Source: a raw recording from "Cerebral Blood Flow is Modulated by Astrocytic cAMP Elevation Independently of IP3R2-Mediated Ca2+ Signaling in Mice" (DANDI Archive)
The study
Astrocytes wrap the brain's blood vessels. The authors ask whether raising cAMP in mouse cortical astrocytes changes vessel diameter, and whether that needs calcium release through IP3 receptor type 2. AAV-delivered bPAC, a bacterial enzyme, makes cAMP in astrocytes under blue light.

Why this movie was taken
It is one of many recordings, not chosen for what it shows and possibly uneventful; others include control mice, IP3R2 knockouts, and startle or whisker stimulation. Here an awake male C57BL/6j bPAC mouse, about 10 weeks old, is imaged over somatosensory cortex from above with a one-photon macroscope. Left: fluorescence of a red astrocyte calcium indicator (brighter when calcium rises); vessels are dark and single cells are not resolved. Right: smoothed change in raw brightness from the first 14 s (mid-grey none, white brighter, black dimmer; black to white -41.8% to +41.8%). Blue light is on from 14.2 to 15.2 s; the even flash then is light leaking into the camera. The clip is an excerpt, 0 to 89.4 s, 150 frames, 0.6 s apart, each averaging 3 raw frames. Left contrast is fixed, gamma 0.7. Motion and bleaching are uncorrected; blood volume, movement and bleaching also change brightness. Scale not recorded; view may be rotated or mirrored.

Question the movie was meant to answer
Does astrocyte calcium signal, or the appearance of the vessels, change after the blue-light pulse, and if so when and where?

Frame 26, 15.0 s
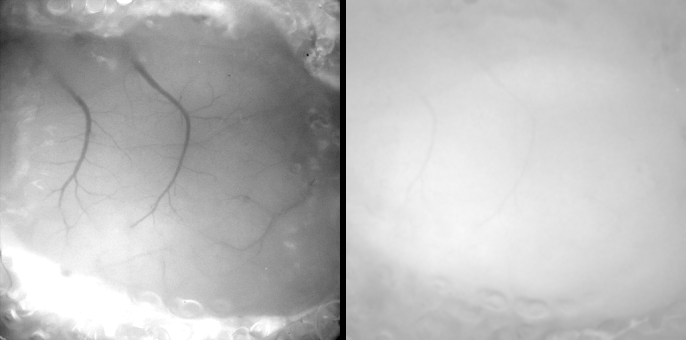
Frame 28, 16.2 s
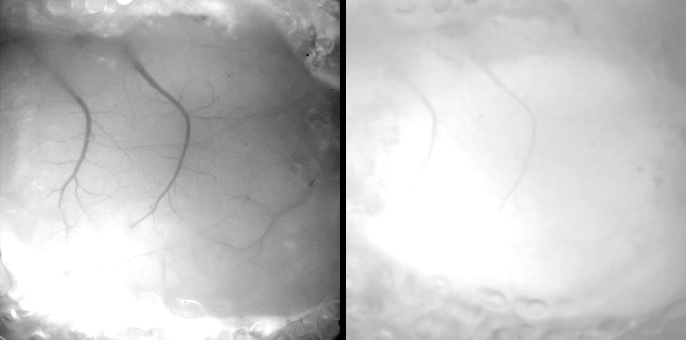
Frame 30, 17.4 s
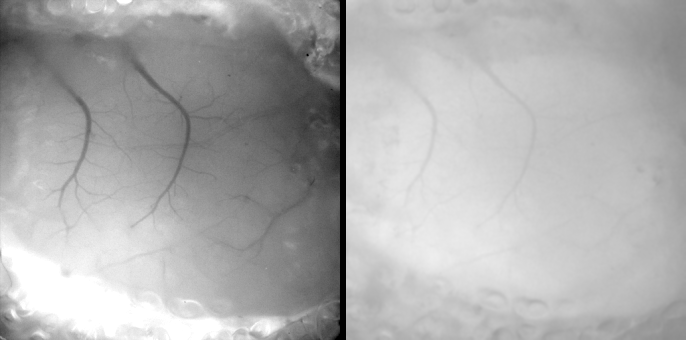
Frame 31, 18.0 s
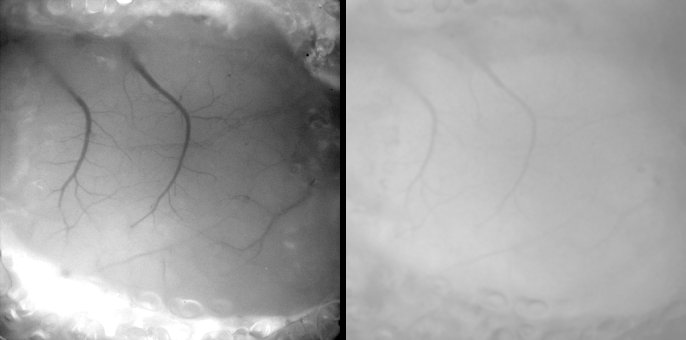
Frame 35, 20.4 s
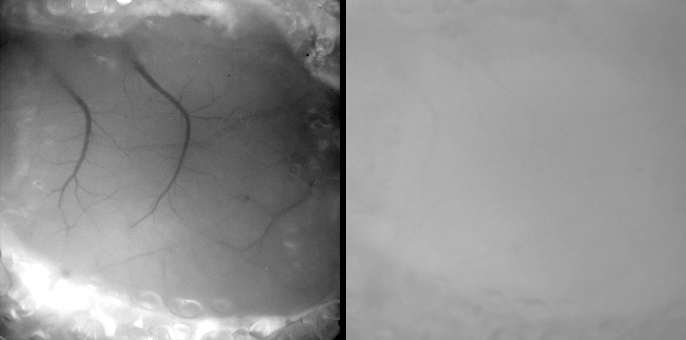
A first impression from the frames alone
Pooled astrocyte signal keeps rising after the blue light ends, then halves in about two seconds. Frames: the cortex gains between 14.4 and 15.0 s and is brighter still at 16.2 s (about 45% above baseline at its strongest, per the notes), while the rim dims at light-off. It has fallen to about a fifth by 18.0 s. Per the notes, a control mouse given the same pulse is back at its pre-light level by 15.6 s. Knowledge: cAMP acting through PKA on IP3R2 release might be expected to build over seconds, and some red indicators photoactivate under blue light. Inference: a bPAC-dependent calcium rise within about a second is faster than a slow PKA route suggests, so direct sensitisation of IP3 receptors, a nucleotide-gated entry route, or fast release onto neighbouring cells deserve testing. The quick decay while cAMP probably persists suggests store depletion, receptor inactivation, strong clearance or growing blood absorption. Different indicator expression in the control could weaken the comparison.

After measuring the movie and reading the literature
Astrocyte glow outlasts the blue light pulse
In five of five recordings from three mice whose astrocytes make cAMP under blue light, a one-second pulse left the astrocyte calcium signal raised for seconds in the dark, halving in 1.5 to 3 seconds, while the single control mouse showed only the light leak.

What cannot be tested comes first. No knockout movie, calcium-insensitive protein, cAMP readout or behaviour record was available, and only one control mouse was seen. Cause and mechanism are therefore inferred.

What is seen is a strong astrocyte-indicator signal that outlasts the pulse. In the first fully dark frame the cortex stands 802-3821 raw units above its pre-light level in five of five bPAC recordings (three mice), against 28 in the one control. In the main movie the pooled peak is +35% at 16.2 s, falling to +19% at 18.0 s.

The headline, that signal keeps rising after light-off, needs narrowing. Between the first two dark frames the main movie gains 82 units, less than its usual fluctuation of 128. The dark rise exceeds fluctuation in three of five bPAC movies (123, 120, 045), not in 122 or 054. Across light-off, leak-corrected signal does grow in all five, but the frame at 15.0 s averages lit and dark time. The rim is not a clean reference either, because it carries the same transient, and the quoted 45% comes from a clipped patch.

Display smoothing did not create the signal, which is equally present in the fluorescence panel. Movement in the main movie is at most 0.05 pixel. Photoactivation of a red indicator should lose over a third of its signal in 0.6 s of darkness (PMC3586699); none of the five falls between 15.6 and 16.2 s, and the control shows nothing.

Arousal is the strongest rival. Control mice can react to such light by sight (PMC10487464), evoked maps resemble spontaneous waves in four of five movies, and the control may have been refractory after a large event 5 s earlier. Against it, evoked events are 2.8-4.4 times the largest later spontaneous wave, and the control is flat.

The decay looks ordinary. Evoked signals halve in 1.5-3.0 s; spontaneous waves have a median of 1.9 s, with 23 of 25 at or below 3.1 s. Depletion or inactivation is not needed, though not excluded. Vessels run slightly darker than their surround at 18.6 s in four of five, so blood may contribute a little.

Signal beyond the leak appears within 1.4 s of light-on in five of five, or four of five with the strictest correction. That is fast, but the route is untested. Nearest is PMC4169180, where a light-driven Gs receptor raises calcium in cultured astrocytes through cyclase, PLC and ATP; PMC13355343 reports no such link in olfactory bulb. New here would be bPAC, awake cortex and timing, probably already in the source paper, which I could not open.

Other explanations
1. Arousal or startle at the light: about 20%. For: control mice dilate vessels to a cortical blue LED, attributed to seeing it (PMC10487464); startle drives astrocyte calcium (PMC6981284); evoked and spontaneous maps are similar in 4/5 (above). Against: 0/1 control; evoked events larger; evoked maps follow baseline brightness (r 0.58-0.83 in 5/5) more than spontaneous maps do (-0.58 to 0.27). Not closed.
2. Photoactivation of the red indicator: about 7%. For: purified R-GECO1 photoactivates under 1 s of 488 nm with half-life 0.56-0.94 s (PMC3586699); the indicator is not named in the record. Against: that decay would lose over a third in 0.6 s, yet from 15.6 to 16.2 s no bPAC movie falls (5/5); 0/1 control. The weak dark rise in the main movie makes this argument rest on the plateau and on the other movies.
3. Leak or camera lag: under 2%; control falls from 536 to 28 raw by 15.6 s.
4. Movement: under 2% in the main movie (at most 0.05 px); 045 shifts by about 0.5 px at 15.6 s, so its details are less secure.
5. Blood volume: vessel-minus-surround differences stay within about 2 points, but vessels do run 0.4-1.9 points below their surround at 18.6 s in 4/5 bPAC movies (045 is near zero) and 0.26 in the control. Capillary volume is untested, so blood may shape the decay slightly.
6. Store depletion or receptor inactivation: untested, not needed.

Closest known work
Nearest, opened: PMC4169180. Blue light on Gs-coupled opto-beta2AR in cultured astrocytes raises calcium, blocked by adenylate cyclase and PLC inhibitors and largely by apyrase or a P2Y1 blocker; EPAC proposed. Same: light, cAMP pathway, astrocyte calcium. Left as new: bPAC rather than a receptor, awake cortex, seconds-scale timing; likely already in the unread source paper.
Others opened: PMC8019746, Opto-alpha1AR (Gq) in anaesthetised cortex, onset 2.8 s, rise 4.9 s, decay 37 s: same kind of readout, different pathway and slower. PMC12554215, DdPAC in cortical astrocytes, blood flow and IP3R2-independent potentiation; passages read show no light-evoked calcium trace. PMC13355343, beta agonist raises cAMP without calcium in olfactory bulb astrocytes: against a universal link. PMC6981284, noradrenaline calcium and cAMP dissociate. PMC3586699, photoactivation. PMC10487464, control light response. PMC5544736, bPAC raises cAMP in HeLa cells.

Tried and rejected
Rim as signal-free reference: rejected. Spontaneous-event analysis in a check indexed time instead of space; discarded, redone in checks. Claim that every movie rises in the dark: tested against fluctuation, holds in 3 of 5 only. Response fatigue in the same mouse (peaks 4453, 1378, 911 raw in 120, 122, 123): not accepted, since baseline gain (pixel slopes 0.44 and 0.72) and spontaneous waves shrink too; order is assumed from file number. 120 is labelled as having no visible pulse but has an even 770-860 raw step in cortex and rim at 14.4 s, consistent with the leak.

